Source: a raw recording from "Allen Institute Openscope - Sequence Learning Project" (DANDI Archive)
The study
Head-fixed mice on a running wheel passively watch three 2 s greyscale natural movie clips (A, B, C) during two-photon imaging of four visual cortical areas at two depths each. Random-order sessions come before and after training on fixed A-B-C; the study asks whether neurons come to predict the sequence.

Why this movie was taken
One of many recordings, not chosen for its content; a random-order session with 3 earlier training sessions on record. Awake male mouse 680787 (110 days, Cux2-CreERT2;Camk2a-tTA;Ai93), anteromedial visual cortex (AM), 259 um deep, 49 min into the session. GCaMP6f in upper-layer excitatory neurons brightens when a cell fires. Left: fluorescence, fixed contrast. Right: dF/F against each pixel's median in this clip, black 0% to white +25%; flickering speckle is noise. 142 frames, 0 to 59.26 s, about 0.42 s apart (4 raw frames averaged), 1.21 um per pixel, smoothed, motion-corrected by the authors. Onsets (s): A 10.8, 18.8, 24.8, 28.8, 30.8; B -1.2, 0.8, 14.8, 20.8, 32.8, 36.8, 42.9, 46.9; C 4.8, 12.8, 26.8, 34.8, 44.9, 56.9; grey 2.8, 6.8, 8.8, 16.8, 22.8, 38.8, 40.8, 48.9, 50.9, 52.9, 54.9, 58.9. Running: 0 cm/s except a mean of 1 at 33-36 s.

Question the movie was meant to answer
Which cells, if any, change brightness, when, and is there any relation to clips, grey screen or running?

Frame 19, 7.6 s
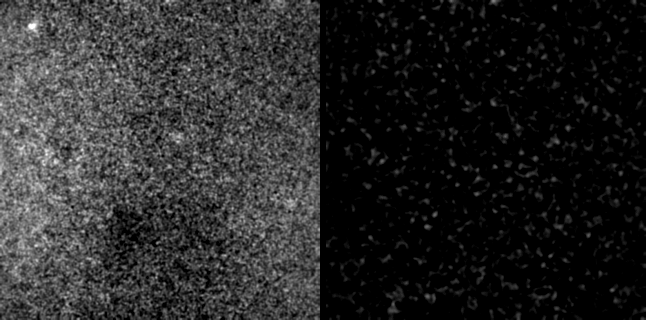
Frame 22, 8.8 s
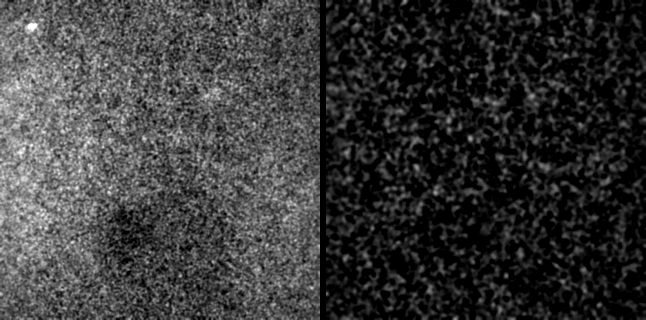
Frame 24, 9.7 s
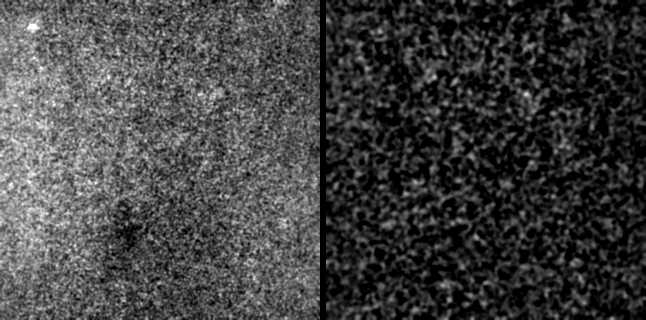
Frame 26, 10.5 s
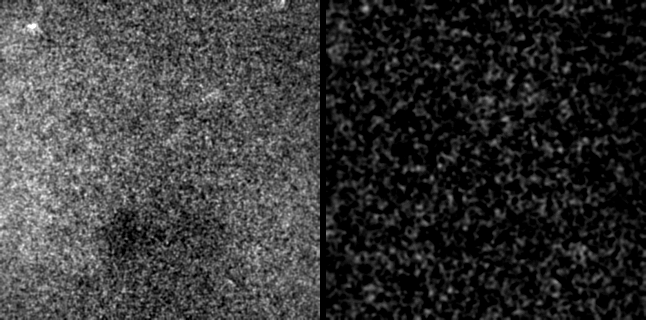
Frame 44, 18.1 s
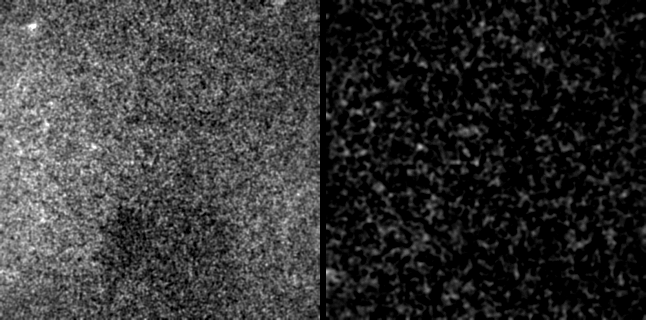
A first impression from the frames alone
The glow after C may depend on whether clip A came within the previous two slots. From the onset list and the earlier notes: diffuse dF/F jumped after C at 12.8 s (order A-C), 26.8 s (A-C) and 34.8 s (A-B-C). It did not jump at onset at 4.8 s (grey-C), 44.9 s (grey-B-C) or 56.9 s (grey-C). So the three C clips with a jump all had A in the preceding 4 s, and the three without did not. The largest glow of the clip (35.3-35.7 s) falls in the third item of the only complete A-B-C triplet, the order this mouse was trained on. Shuffling by clip identity, as already done, would miss a context effect. Inference: neuropil in AM could carry recent sequence history, a prediction of C, or an error when B is skipped. This split was found after looking, with six trials and one confounded by slow running. The sheet is also somewhat raised at 57.2 s, which weakens it. Chance is a serious rival.

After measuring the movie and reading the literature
Glow after clip C: history effect unproven
In one minute of recording, the diffuse brain signal rose after clip C in the 3 of 6 showings that closely followed clip A, but the split was picked after looking, one of the three included running, and only a second session of the same mouse leans the same way after correction.

What is seen. The diffuse signal moves as one sheet. From the 0.9 s before C to the 2 s after, it rose in 3 of 3 trials with A in the previous two slots and fell in 3 of 3 without. That is the best six trials can do, p = 0.05. The wording 'glow only after A' goes too far: a no-A C peaks at 57.2 s, and 7 of 13 clear peaks lie in grey.

What is missing. The decisive test, all C trials of the session with pupil size, could not be run. No pre-training session was supplied, so learning is untested.

Against a context effect. The rule was found by looking. Of 24 similar history splits, 74% of time-shifted traces give at least one perfect separation and 10.6% reach this size. The signal just before a slot that follows A is low in 4 of 4 random-order movies, clearly in two, so changes after A are inflated. The largest trial holds the clip's only running, although its main rise follows C onset. In three other random-order movies pooled, the level after C, adjusted for the starting level, differs by only 0.15-0.38 SD (p 0.22-0.38). In the same mouse's training movie, where every C completes A-B-C, there is no mean rise in 9 trials. Both A-B-C trials in PM fall.

For a context effect. These results went against my reading. The strong link between starting level and jump is arithmetic, as random onsets give the same value, so it explains nothing by itself. After adjustment and without the running trial, this mouse's two AM sessions still differ by 0.85-1.03 SD (5 v 7 trials, p about 0.01). This is partly circular; the independent session alone has 3 v 4 trials and p 0.05-0.11. B or grey after A shows no general rebound.

Processing. Averaging four frames gives 0.42 s steps, which blurs onset timing but cannot sort C trials by history. The right panel shows only rises above each pixel's median, so it hides the falls; I used the left panel. A 59 s excerpt with six C trials is the main way in which the data could have produced the split. Small focus or gain changes are not excluded: static texture also rises with the signal (r 0.71).

Judgement. Chance with selection, lower signal after A and one running trial: 65%. Ordinary history effect: 20%. Learned prediction: 4%. Coherent spontaneous and visual neuropil signals are known in V1 (PMC5519560), and recent history is the usual confound for sequence effects (PMC12803279). The record gives no result and no source paper was found.

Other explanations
1. Ordinary recent-history effect in AM neuropil (adaptation or carry-over from A, no learning). For: adjusted same-mouse result, 5 v 7 trials. Against: not in PM; pooled other movies p 0.22-0.38; AM training movie none in 9. About 20%.
2. Learned prediction or error from A-B-C. Against: 1 A-B-C trial here, with running; no mean rise in 9 A-B-C trials of the same mouse's training movie (an earlier session, after one training session); both PM A-B-C trials fall, -0.63 and -0.27. No pre-training movie, so untested as learning. About 4%.
3. Running or arousal for the 35.3-35.7 s peak only. For: only running of the clip (mean 1 cm/s, 33-36 s). Against: the main rise comes after C onset (34.9 s 1.07, 35.3 s 3.17, 35.7 s 4.19), with only a small rise to 0.98 at 34.0 s, and other peaks occur without running. About 50% for that one trial.
4. C-locked early visual response whatever preceded. For: early rise then fall in the C average of 4 of 4 random movies. Against: nearly absent at 4.8 s, weak in the AM training movie. May coexist with any of these.
5. Optical cause (laser, focus, z). Template match is not reduced at 35.3-35.7 s (0.44, 0.47; median 0.42). Against me: template match and static texture rise with the signal (r 0.41 and 0.71), as slight z movement or gain could also do; the dark vessel follows the field (r 0.83); the bright-spot gain test could not decide (slope 1.16 +- 1.32). About 10%, not excluded.

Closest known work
Nearest opened: PMC5519560 (passages): neuropil in mouse V1 responds visually and fluctuates coherently over >=200 um without a stimulus cause. Same: diffuse field-wide signal, two-photon. Differs: gratings, V1, no sequence. Left as new would be only dependence on the preceding clip in AM, which is not established.
PMC10849505 (opened by passages): L2/3 V1 after sequence training; raised activity at an omitted element, no significant error response to a substituted one. Differs: gratings, somata, V1.
PMC12803279 (opened by passages): recent history and adaptation versus learned order in V1 oddball sequences. Same question, different stimuli and cells.
PMC12696618 (not opened, abstract): sequence plasticity in anterior cingulate.

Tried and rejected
Correlation of starting level and jump (-0.55 to -0.85 in 6 of 6 movies): not evidence, since random onsets give -0.75 (5-95%: -0.88 to -0.60) by arithmetic alone. 'A immediately before' as the rule: main jump 1.81 SD, p 0.13; level 0.22 SD, p 0.40. General rebound after A: B or grey after A 0.75 v 0.46 (2 trials) in main, 0.59 v 0.56 in others, so no general rebound. Clip identity: A has the lowest mean in 4 of 4 random movies, significant in 1 of 4 (V1) and in the V1 training movie; not lowest in AM training (+0.02). Bright-spot gain test undecided because of clipping.

